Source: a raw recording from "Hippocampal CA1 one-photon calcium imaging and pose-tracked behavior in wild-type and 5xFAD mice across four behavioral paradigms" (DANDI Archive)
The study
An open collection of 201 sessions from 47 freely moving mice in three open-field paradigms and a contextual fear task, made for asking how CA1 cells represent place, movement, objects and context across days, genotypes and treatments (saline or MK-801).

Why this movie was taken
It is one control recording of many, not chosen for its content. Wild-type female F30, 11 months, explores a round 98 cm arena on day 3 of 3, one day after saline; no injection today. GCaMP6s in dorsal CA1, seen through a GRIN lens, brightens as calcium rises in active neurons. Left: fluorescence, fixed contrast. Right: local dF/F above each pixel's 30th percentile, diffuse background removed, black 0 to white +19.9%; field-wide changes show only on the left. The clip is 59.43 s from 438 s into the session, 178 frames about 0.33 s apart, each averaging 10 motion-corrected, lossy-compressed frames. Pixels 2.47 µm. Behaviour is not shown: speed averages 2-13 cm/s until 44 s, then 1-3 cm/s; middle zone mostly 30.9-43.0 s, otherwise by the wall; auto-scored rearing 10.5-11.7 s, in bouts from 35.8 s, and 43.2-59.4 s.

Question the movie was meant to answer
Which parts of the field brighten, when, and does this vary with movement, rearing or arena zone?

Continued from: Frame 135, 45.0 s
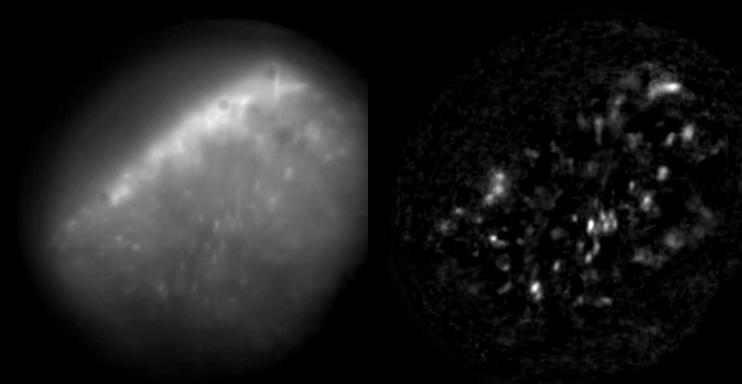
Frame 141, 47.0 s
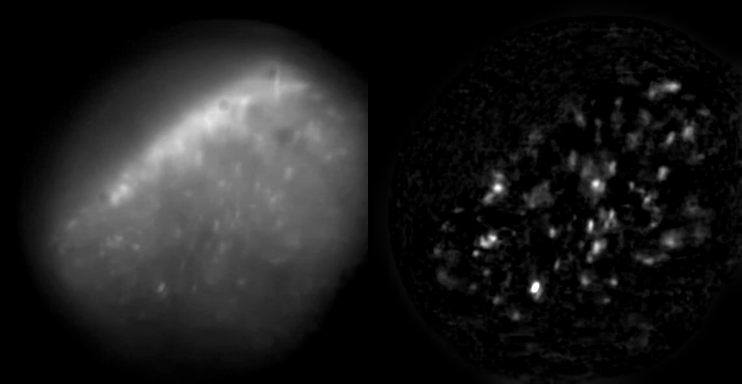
CA1 keeps turning over its active cells while the mouse rears near the wall at only 1-2 cm/s, so running through successive place fields cannot be the whole explanation. The lower-field cell that returned at 45.0 s saturates the display by 46.0 s and stays bright, consistent with repeated spiking. At nearly the same time, a compact cell near the band's lower end brightens and another, nearer the band's edge, strengthens. Such near-coincidence could reflect shared drive, and in other work sharp-wave ripples recruit cells together during immobility, but the mouse is rearing and three onsets within slow frames are weak evidence.

The mid-field core and its curved cluster dim gradually as spiking probably slows, while the hook below strengthens again by 46.7 s. Above them, a soft patch appears at 46.3 s and a compact source sharpens within it by 47.0 s, probably a neuron with out-of-focus cells or neuropil. The thin arc on the far side is more likely tissue shift.

Raw fluorescence across the field falls another 5%, so the diffuse signal declines with speed even as single cells reach saturation.

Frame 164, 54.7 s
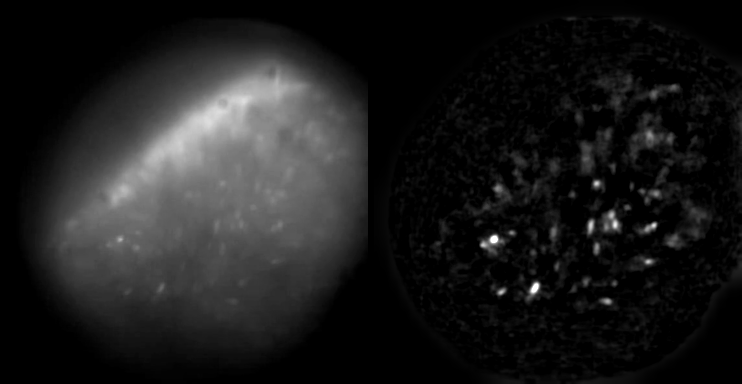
CA1 holds a small core of active cells for most of these eight seconds, while the mouse rears near the wall and barely moves. The lower-field cell stays bright throughout, and a cell near the band's lower end saturates the display by 49.7 s and remains bright, also in raw fluorescence. Such persistence far outlasts one transient, suggesting repeated firing. Place cells would do this if the mouse stays within their fields, but posture or immobility could also drive it.

Others turn over: band-edge and several far-side cells dim, while small lower-field cells join by 49.7 s. The mid-field source inside the soft patch weakens, peaks around 51-52 s, then declines, while the patch itself is gone early, so the two are separable. The lower edge of the thin arc becomes a lasting elongated source, so part of that arc was probably cellular rather than tissue shift.

No field-wide burst appears. The soft patches near the band at 54.7 s may be neuropil or tissue shift.

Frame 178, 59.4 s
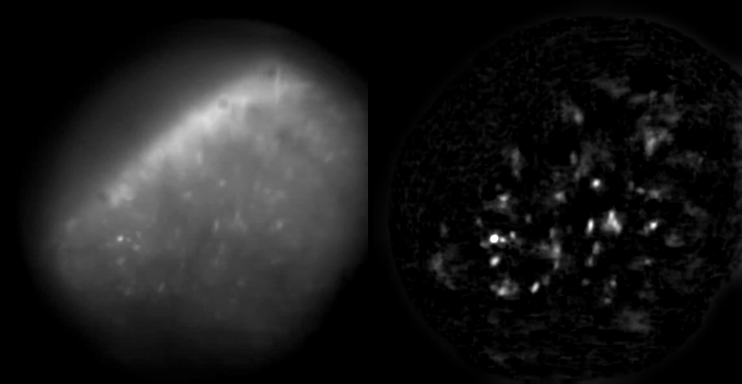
CA1 keeps its small core active to the end of the clip, but the core's membership drifts while the mouse still rears near the wall at 1-2 cm/s. The cell near the band's lower end never fades, consistent with continued firing, whereas the persistent lower-field cell dims gradually from about 56 s, as expected when spiking slows. Beside the first cell, two small neighbours come on between 57.1 and 57.8 s. In the last half second a compact cell below it and several other small sources brighten nearly together, too few to tell from chance.

Mid-field, a narrow cell brightens by 55.1 s and then slowly weakens; the cell nearer the band becomes brighter by 57.8 s, probably through renewed firing. The far-side soft patch sharpens by 56.4 s and then fades, so an out-of-focus cell or tissue shift remains possible.

Raw fluorescence across the field stays near its lowest, close to its level in the first seconds, when the mouse was also slow; a return to the starting level argues against bleaching. Slow, rearing behaviour thus goes with low diffuse signal but long-lasting activity in a few cells, and position, posture and speed cannot be separated here.

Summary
CA1 represents ongoing experience through sparse, shifting groups of neurons. Calcium enters as cells spike and GCaMP6s brightens, then fades over a second or more, so steady brightness implies repeated firing. From 0 to 30 s, as the mouse moved near the wall, small groups handed activity on, mostly in staggered fashion, but about nine sources came on together at 18.5 s. The largest event followed: from 29.5 s raw fluorescence across the field rose 21%, peaking at 35.3 s, and the clearly brightened area grew more than tenfold by 34.2 s, as the mouse sped up to 11-13 cm/s and entered the middle zone. Both were falling before the rear at 35.8 s. After the mouse returned to the wall and slowed while rearing, the field dimmed by about 14% (43.3-59.4 s), yet a small core stayed active for many seconds. The final level was near the initial one, so bleaching cannot explain these changes.

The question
The movie answers this partly. Compact sources brighten mainly in the mid-field, near the band's lower end and farther from the band; the band itself joins strongly at 32-36 s. Movement is the best-supported correlate: raw field brightness follows speed (r about 0.7 over 2 s bins), as it does, with varying strength, in four other recordings from the dataset. Local brightening follows speed only because of the 30-44 s run. In other work CA1 calcium events are more frequent during running [PMC10641898], although voltage imaging found lower pyramidal firing [PMC12517686]. Zone entry coincides with the fastest running, so the two cannot be separated. Rearing has no consistent effect: the field rises about 10% around the first rear (10.7-13.1 s) but falls during later ones. Blood flow, which surges in hippocampus after running in rats [PMC7713412], and focus could also alter raw brightness.

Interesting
First, the rise at 29.5-35.3 s. It could be widespread spiking and neuropil calcium driven by running, or place coding of the middle zone. I am confident that it happened and that sideways motion did not cause it, less so of its cause. Compare all zone entries at matched speed, with a calcium-insensitive reference channel.

Second, the joint onset at 18.5 s, mostly near the band's lower end, where later onsets are separate. It could be a brief synchronous ensemble. Confidence in the event is good, in its mechanism low. Use the full frame rate and add field-potential recording.

Third, cells recur. One near the band's lower end and one in the lower field are bright from 32-33 s in the middle zone and again at 45-59.4 s by the wall. Both first came on while the mouse ran without rearing, so tuning to rearing or slow speed alone does not fit. CA1 cells with several place fields, known in large enclosures [PMC3137630], could. The lower-field match is within about 1 µm, the other within about 4 µm. Extract the cells and model position, speed and rearing across the session.

